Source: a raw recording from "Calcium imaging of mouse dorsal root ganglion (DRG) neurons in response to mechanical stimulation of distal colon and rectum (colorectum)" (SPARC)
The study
The authors remove the mouse colorectum with its spinal nerves and DRGs attached, keep it in Krebs solution at 32–34°C, and image whole ganglia while stimulating the colorectum mechanically and then chemically, to characterise colorectal afferents and locate them among the ganglia.

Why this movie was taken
It is one of many routine recordings, not chosen for what it shows. It films the T13 ganglion of one female mouse (18.2 weeks, saline group) in widefield. VGLUT2 sensory neurons express GCaMP6f, brighter when calcium rises; only a small share of a ganglion's neurons serve the colon. The stimulus, read from the file name, is probably graded distension (15 to 60 mmHg); onset times are not recorded. Top panel: fluorescence as deposited, reduced in size. Bottom panel: the same field, aligned, showing each spot's rise over baseline relative to its surroundings (black none, white 4%), lightly smoothed. It hides changes shared by the whole field; focus shifts, movement or drifting debris can light it up, and rings or crescents are probably dust. 175 frames cover about 35 s (timing inferred from this mouse's other recordings); one frame in 12 was kept, so brief events can be missed. Scale not recorded.

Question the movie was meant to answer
Do any neurons in this ganglion change their calcium signal during the recording, and if so which, when and for how long?

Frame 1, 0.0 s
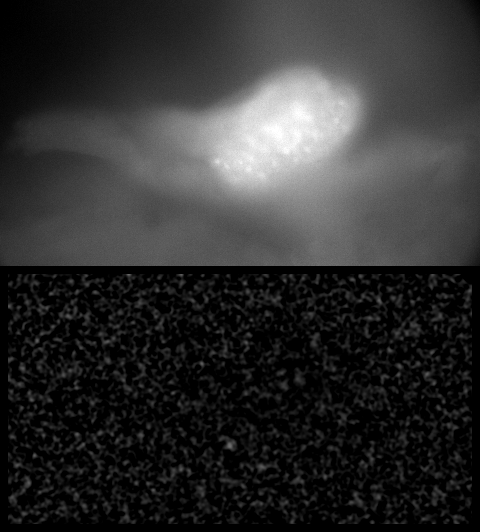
The T13 ganglion is a swelling on the spinal nerve packed with sensory cell bodies, each sending one process to the periphery and another toward the spinal cord. It is the bright oval mass here, with dim nerve trunks leaving both ends. The GCaMP6f signal comes from VGLUT2 neurons, a class that includes most DRG afferents. The brightest points, clustered along one flank and one end, are probably individual somata near the focal plane, while deeper cells blur into the general glow. Resting brightness mixes indicator level, depth and calcium, so a bright cell is not necessarily an active one.

In colorectal afferents, wall stretch opens mechanosensitive channels in the endings and spikes travel to the ganglion. When they invade the soma, voltage-gated calcium channels open and GCaMP6f brightens, typically rising fast and decaying over about a second or more after firing stops. Distension, if that is the stimulus, should therefore pick out a few scattered somata, since most T13 neurons serve other targets.

At this moment the ganglion looks quiet: the change map shows similar noise inside and outside it. One faint patch at the ganglion's lower margin stands slightly above that noise, but its crescent-like shape makes dust as likely as a neuron.

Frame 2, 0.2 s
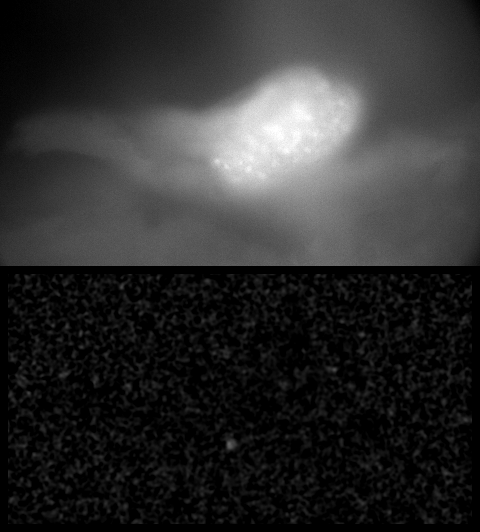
The ganglion as a whole stays quiet over this fifth of a second, with no new neuron clearly brightening. The clearest candidate is still the small patch at the lower margin, beside the cluster of bright somata. It holds its place at about the same modest level, roughly 1 to 2% above baseline, and now looks compact and rounded rather than crescent-shaped. The map averages neighbouring frames and is noisiest at the start of the recording, so the rounder outline and the dimming speckle on and off the ganglion reflect falling noise, not a change in the cell. A soma with slightly raised calcium remains as possible as a still speck, and persistence over 0.2 s adds little to choose between them.

If it is a neuron, its calcium was already up when recording began, so its onset is lost and cannot be tied to a stimulus. A smooth decay or a second rise in the same spot would favour a neuron.

A fainter point near the somata at the far end is also just above noise. It too may be a cell whose calcium was raised before the recording started.

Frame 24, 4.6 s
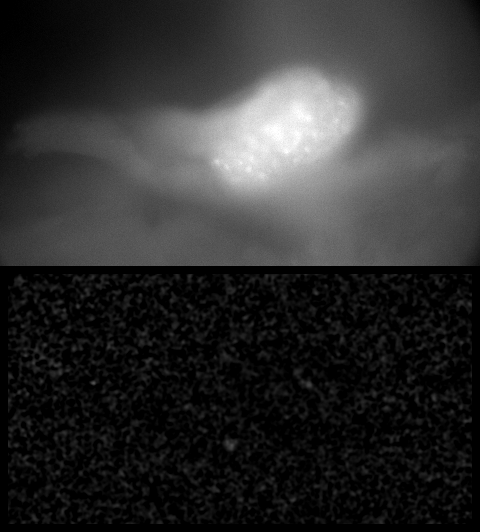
A neuron about midway along the ganglion, beside the brightest tissue, probably starts firing and keeps its calcium up. Its spot lies at baseline at first, begins to rise at about 0.6–0.8 s, reaches a level of about 2–3% above its surroundings by 2.5 s and holds it until about 3.8 s. By 4.6 s it has lost about a third of that rise but has not returned to baseline. A climb over about 2 s to a maintained level fits repeated spikes, each adding calcium before the last is cleared, rather than one short train. In the same kind of preparation the GCaMP6f signal of a single spike is gone in 1–2 s and begins to sum above about 0.5 Hz (PMC6513768). A focus shift is a weak alternative, because the sharply focused bright somata show no matching change. No stimulus can be assigned.

The patch at the lower margin persists throughout, dimming only slightly. That makes my earlier idea of a decaying tail less likely: one brief burst should have faded more in 4 s. Either that neuron keeps firing, or the patch is a static or focus effect. The faint point at the far end sinks to its lowest level by about 4.3 s. The rest of the ganglion shows no coordinated response.

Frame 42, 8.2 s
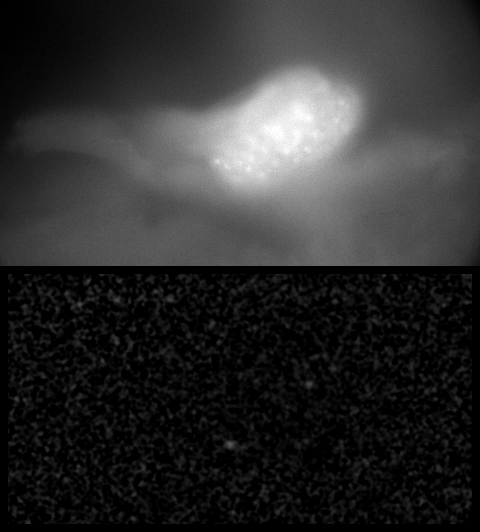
A soma near the far end probably discharges briefly, the clearest change so far. Its signal lies at its lowest at 4.3 s, begins to rise at about 4.8 s, climbs within about a second to roughly 2–3% above its surroundings at 5.8–6.0 s, and is largely down by 7 s. A rise of about a second and a similar decay fit a short train of spikes followed by calcium clearance, and the spot is as small as an in-focus soma. A weaker rise starts in the same place at about 8.0 s, as a second burst from one cell would. A brief response to distension and spontaneous firing would look alike here.

The mid-ganglion soma regains its level by about 5.2 s and holds it until 8.2 s, so that neuron, if real, fires steadily at a low rate. The lower-margin patch also persists, fading very slowly and with no events of its own, which suits a static or drifting feature better than a firing cell.

Neither the ganglion nor the nerve trunk moves measurably, so movement does not explain the far-end rise. There is still no population response.

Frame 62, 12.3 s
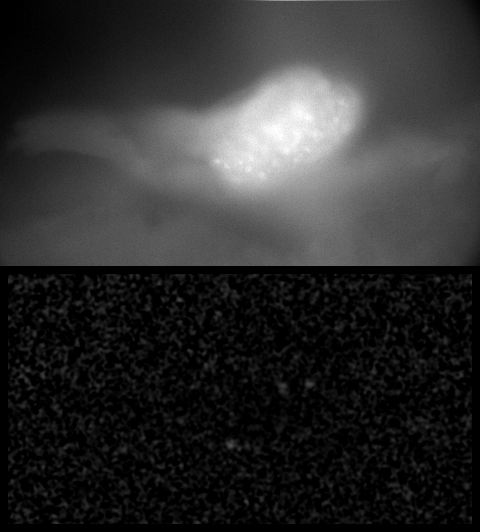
A source in the ganglion's brightest central tissue, close to the mid-ganglion candidate, probably raises its calcium. It starts at about 8.4 s, climbs over about 2 s to roughly 2% near 10.3 s, and then declines slowly, still at more than half its peak at 12.3 s. A climb followed by slow decline suggests a train of spikes, with calcium entering faster than the cell clears it and then the reverse. The glow is about twice as wide as an in-focus soma, so it is probably a deep cell seen out of focus, or several neighbours together.

The mid-ganglion spot stays raised, dipping only slightly near this peak. The far-end soma that brightened at about 5–7 s rises weakly again from 8.0 to about 9.1 s, which strengthens the case that it is a neuron firing in bouts. The lower-margin patch continues its slow fade.

The bright somata keep the same sharpness within measurement error, so refocusing is a weak explanation for the central rise. Most of the ganglion remains at noise, and no stimulus can be assigned.

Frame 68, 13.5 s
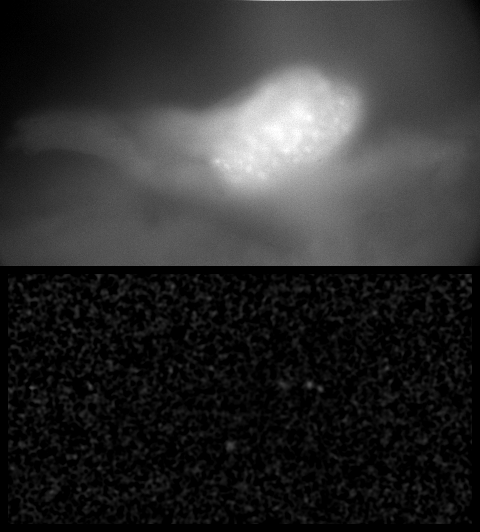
The active sites change little in this second. The central source stays raised at about 1%, down from its earlier peak but not yet cleared. Its decline over several seconds is slower than the 1–2 s in which a spike's GCaMP6f signal usually disappears in DRG somata (PMC6513768), so either firing tapers off gradually or the change is not a spike train. The neighbouring mid-ganglion soma keeps its level, as a steadily firing neuron would, and the lower-margin patch continues its slow fade without any event.

A small point appears right beside the mid-ganglion soma at 13.5 s. It could be an adjacent cell starting to fire, but one frame is not enough. Faint specks also flicker along the nerve trunk, where cell bodies are not expected. The tissue shifts by a small fraction of a soma's width around this time, so slight movement is the likelier cause of such specks. There is still no population response.

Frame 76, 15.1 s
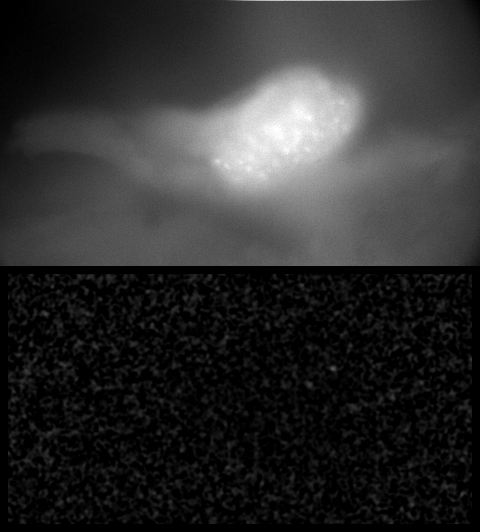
The far-end soma that brightened earlier probably begins firing again. Its signal leaves baseline at about 13.7 s, is clear by 14.5 s and holds through 15.1 s, at the same small site as the rise near 6 s. A return at one place is what a neuron active in bouts would show, although the origin of its firing, gut stretch or spontaneous, is not visible.

The earlier signals decline slowly. The central source continues its gradual fade and is close to noise by about 15 s. The lower-margin patch weakens, and the mid-ganglion spot keeps most of its level. These declines run over several seconds and began at different times, so they are not one abrupt change. Calcium clearing as firing tapers off could produce them. A slow loss of signal over the recording could do so too, and for the lower-margin patch this is likelier, because it has followed the ganglion's slow dimming closely. The sharply focused somata do not change in sharpness, so a sudden refocus does not explain the far-end rise.

The point beside the mid-ganglion soma lasts only until about 13.7 s, so it was probably not an event.

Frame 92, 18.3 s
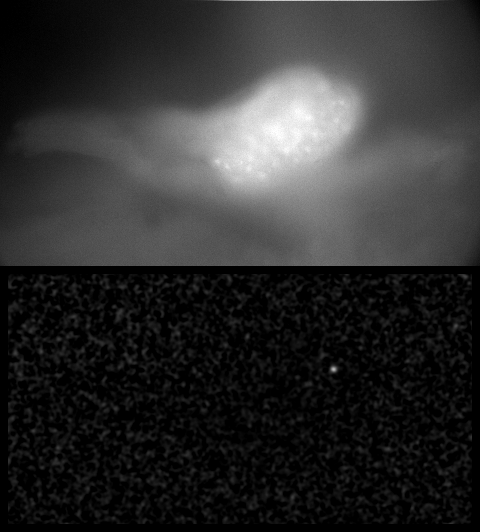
The far-end soma is probably building up calcium, making it the strongest candidate so far. It climbs gradually from its start near 13.7 s, is clear throughout and brightest at about 18.1–18.3 s. The rise is 2–3% in the smoothed map and about 4% when its brightness is compared directly with the tissue around it. In similar preparations one spike usually adds more than 3% and clears within 1–2 s (PMC6513768). A climb over more than 4 s with no separate steps therefore suggests repeated firing whose spikes are diluted by surrounding glow, each adding calcium before the last is cleared. A slowly adapting afferent under increasing stretch could do this, as could spontaneous firing; without stimulus times they cannot be told apart.

Refocusing is a weak explanation. Several bright somata in sharp focus, including the one beside this cell, vary far less.

The mid-ganglion spot stays raised to about 17 s and then begins to fall, so that neuron is probably slowing its firing. The central site has returned to baseline. The lower-margin patch reaches baseline by about 18 s, ending a smooth fade without any event.

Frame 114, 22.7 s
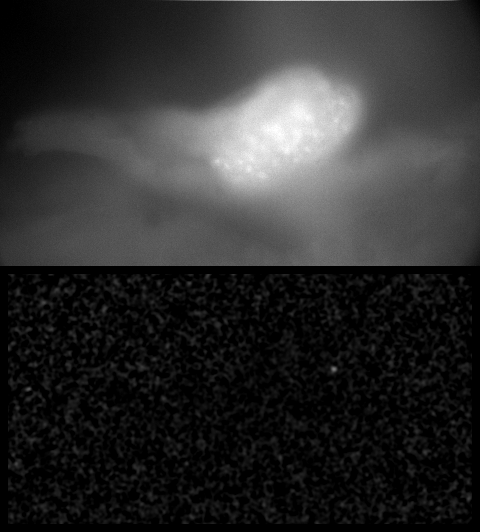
The far-end soma probably keeps firing at a fairly steady rate. Its signal peaks near 18.1 s, eases by about a fifth over the next two seconds, holds a plateau to about 21.9 s and begins to decline by 22.7 s. After a single burst GCaMP6f would be mostly gone within 1–2 s, so a signal lasting about 9 s from its onset suggests continuing spikes. A peak followed by a slightly lower level is what an afferent adapting to sustained stretch would give, though slowing spontaneous discharge fits equally well.

A second source joins it briefly at the margin of the far end. It rises within about half a second at 21.4 s, to about 1%, and has largely decayed by 23 s. A fast rise and a decay of about 1.5 s have the shape expected of a brief burst. The glow is wider than an in-focus soma, so a deep cell is likely; it is small enough that this remains a candidate only.

The sharpness of the bright somata does not follow the far-end signal, so refocusing does not explain the plateau. The mid-ganglion signal continues to fall toward baseline.

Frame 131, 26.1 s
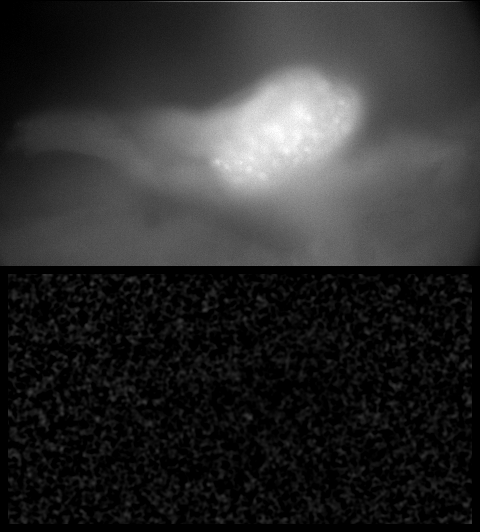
The far-end soma probably tapers off its firing. Its signal falls steadily through this interval, with small fluctuations, and is back close to baseline by about 26 s, so the episode that began near 13.7 s lasted about 12 s. A decline spread over about 4 s is slower than the 1–2 s in which GCaMP6f recovers once spikes cease (PMC6513768), so the firing rate probably fell gradually instead of stopping at once. It could follow a slow release of distension, but a spontaneous bout winding down would look the same. The brief source at the far margin is back near baseline by about 23.5 s.

Another soma probably becomes active near the lower-margin somata. Its signal leaves baseline at about 24.2 s, reaches a little over 1% within half a second and stays there to 26.1 s. The tissue makes small shifts in this period, a fraction of a soma's width, and the onset falls close to one of them. However, the signal does not reverse when the tissue shifts back, so movement alone explains it poorly.

The bright somata do not visibly refocus, and the rest of the ganglion stays quiet.

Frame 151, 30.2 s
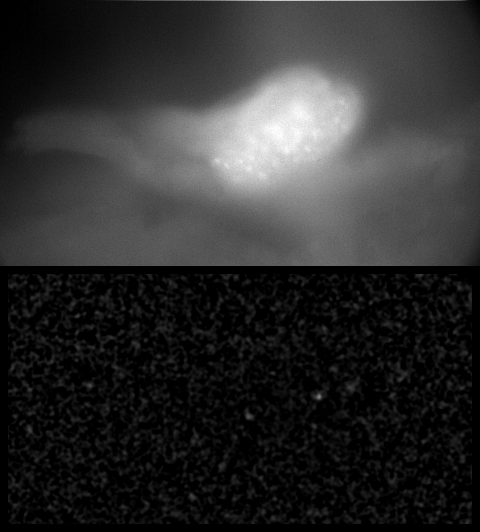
Two somata probably fire more strongly, one after the other. The one near the lower-margin somata, already slightly raised since about 24.2 s, rises again from 27.0 s, peaks at 27.8–28.2 s at about 3% and has fallen to about half of that by 30.2 s. A fresh rise over about a second with a slower decline fits a train of spikes on top of ongoing low-rate firing.

A second soma, between the mid-ganglion and the far end, starts at about 28.0 s. It rises steeply over the first half second, is strongest at 29.0–29.8 s at about 3%, and remains raised at 30.2 s. It lies about five soma widths from the cell active from 13.7 to about 26 s, so it is a different neuron. It brightens as the first dims, and neither onset falls on a tissue shift, so movement explains the pair poorly.

The mid-ganglion soma does the opposite: it falls below its earlier level from about 26.7 s and is lowest near 30.2 s. The change map shows only rises, so this drop does not appear there. If that neuron had been firing steadily, it has probably now fallen silent.

Staggered onsets could reflect different stretch thresholds or independent spontaneous firing. A diffuse glow returns at the far margin by 30.2 s, where the brief rise occurred at about 21.4–23 s. Most of the ganglion stays at noise.

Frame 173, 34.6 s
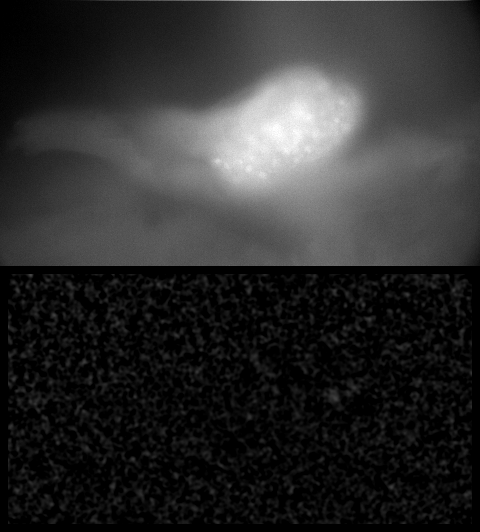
The two recently active somata behave differently as firing probably slows. The one between mid-ganglion and far end fades from 30.2 s to baseline by about 33 s, so its episode lasted about 5 s. The one near the lower-margin somata falls to about 1% by 31 s but stays slightly raised to 34.6 s, so it probably keeps firing at a low rate.

The mid-ganglion soma recovers from its low abruptly, gaining about 1.5% within less than half a second at 31.4 s. This is the sharpest rise in the recording, and the tissue is not moving then. A fast rise of this kind suits a spike or a brief burst, with calcium entering in milliseconds and GCaMP6f following.

At the far end, a diffuse glow at the margin is strongest at 30.6–31.4 s and then weakens. A second site nearer the ganglion's middle grows from about 31.5 s and is the brighter of the two at 34.6 s. Each keeps its own place, so nothing needs to move: two deep cells, or groups of cells, active in turn would look like this, although their breadth and low level leave them uncertain.

The bright somata keep their sharpness. There is still no population response: a few somata may have fired for seconds each, and none can be tied to distension.

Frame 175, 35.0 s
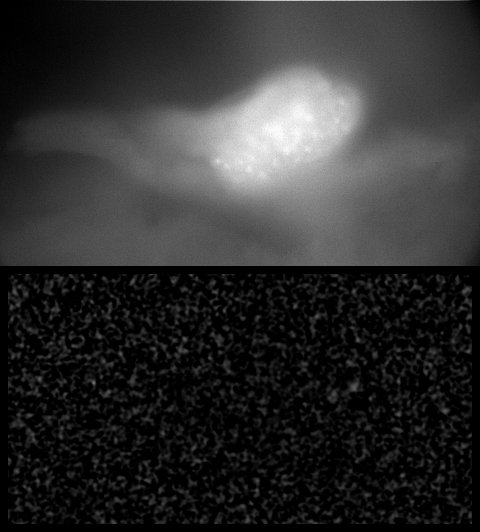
The ganglion ends the recording without any neuron clearly starting to fire in this last fraction of a second. Both diffuse far-end sites are still raised at 35.0 s, the one nearer the ganglion's middle at about the same level as at 34.6 s and the one at the margin apparently brighter. That apparent swing cannot be read as calcium: GCaMP6f clears too slowly to reverse a balance in 0.2–0.4 s, and noise rises both on and off the ganglion in the final frame, where the map has fewer neighbouring frames to average. A single speck on the nerve trunk is no event for the same reason.

The mid-ganglion soma rises slightly over the last half second, as it might at the start of another bout, but the recording stops before this can be confirmed. The soma near the lower-margin somata drops back toward baseline.

The best candidate remains the far-end soma active from about 13.7 to 26 s, because it also rose at about 5–7 s in the same place. The bright somata in sharp focus showed no comparable change.

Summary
A dorsal root ganglion holds the cell bodies of sensory neurons. Stretch of the gut wall excites afferent endings, spikes travel in and invade the soma, calcium enters, and GCaMP6f brightens until calcium is cleared. Only a few T13 neurons should serve the colon. The ganglion never showed a population response here. Several fixed sites changed by about 1–4% of local brightness, at different times:

- A far-end soma rose briefly at about 5–7 s, weakly at 8–9 s, then climbed from 13.7 s, peaked at 18.1 s, held a plateau to about 22 s and was back near baseline by about 26 s.
- A mid-ganglion soma rose at 0.6–2.5 s, stayed up to about 17 s, fell below its earlier level by 30 s and jumped back at 31.4 s.
- A broad central source was raised from about 8.4 to 16 s.
- A soma near the lower-margin somata rose at 24.2 s and again at 27 s, peaking at 28 s.
- A soma toward the far end was active from 28.0 to about 33 s.
- Two diffuse far-end sites changed weakly, one at 21.4–23 s and from about 30 s, the other after 31.5 s.
- The lower-margin patch faded smoothly from the start to about 18 s, in step with the ganglion's slow dimming.

Focus did not swing in and out: the sharpness of the bright somata fell slowly by about 4% over the recording, and movement after alignment stayed within a small fraction of a soma's width.

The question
Yes, probably, though the cause is unknown. Four compact sites changed by about 3–4%, while the bright, focused somata varied by about 1%, so focus and movement explain them poorly. The far-end soma is the best case: about 12 s long (13.7 to about 26 s; strongest at 18.3 s, near baseline at 26.1 s), with an earlier brief rise at the same place. Next are the soma active at 28.0–33 s, the one near the lower-margin somata, raised from 24.2 s almost to the end, and the mid-ganglion soma, raised from the start to about 17 s. The central and diffuse far-end sources are weaker, and the lower-margin patch is probably slow drift or bleaching. Two changes began within about half a second, at 28.0 and 31.4 s; the others were slower. In another recording of this same ganglion plane, made during shear flow, several of the same sites also changed slowly, so their activity is not specific to distension. Without stimulus times none can be tied to it, and deep or very brief responses could have been missed.

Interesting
1. The far-end soma gave a rise of about 1 s, then a climb over 4 s, a plateau and a decline over 4 s. In this kind of preparation a single spike usually gives more than 3% and is cleared in 1–2 s (PMC6513768), so the long episode would need sustained firing. It could be a slowly adapting afferent or a spontaneous bout. Confidence: moderate that the cell changed, low on the cause. Test: full-rate traces with a pressure record and repeated distensions.

2. The mid-ganglion soma dimmed below its earlier level while others rose, then jumped back within half a second. A tonically active neuron that paused and fired again would look like this. A map of rises alone hides such falls. Confidence: low to moderate. Test: full-rate recording for single-spike steps, then blocking conduction from the gut to see whether the tonic signal stops.

3. The last pair of somata rose in sequence, with their main rises about 1 s apart (27.0 and 28.0 s), and both sites also changed during shear flow. This could reflect different stretch thresholds or independent ongoing activity; recurrence without distension favours the latter. Confidence: low. Test: graded pressure steps against an unstimulated recording; threshold differences should keep the order.

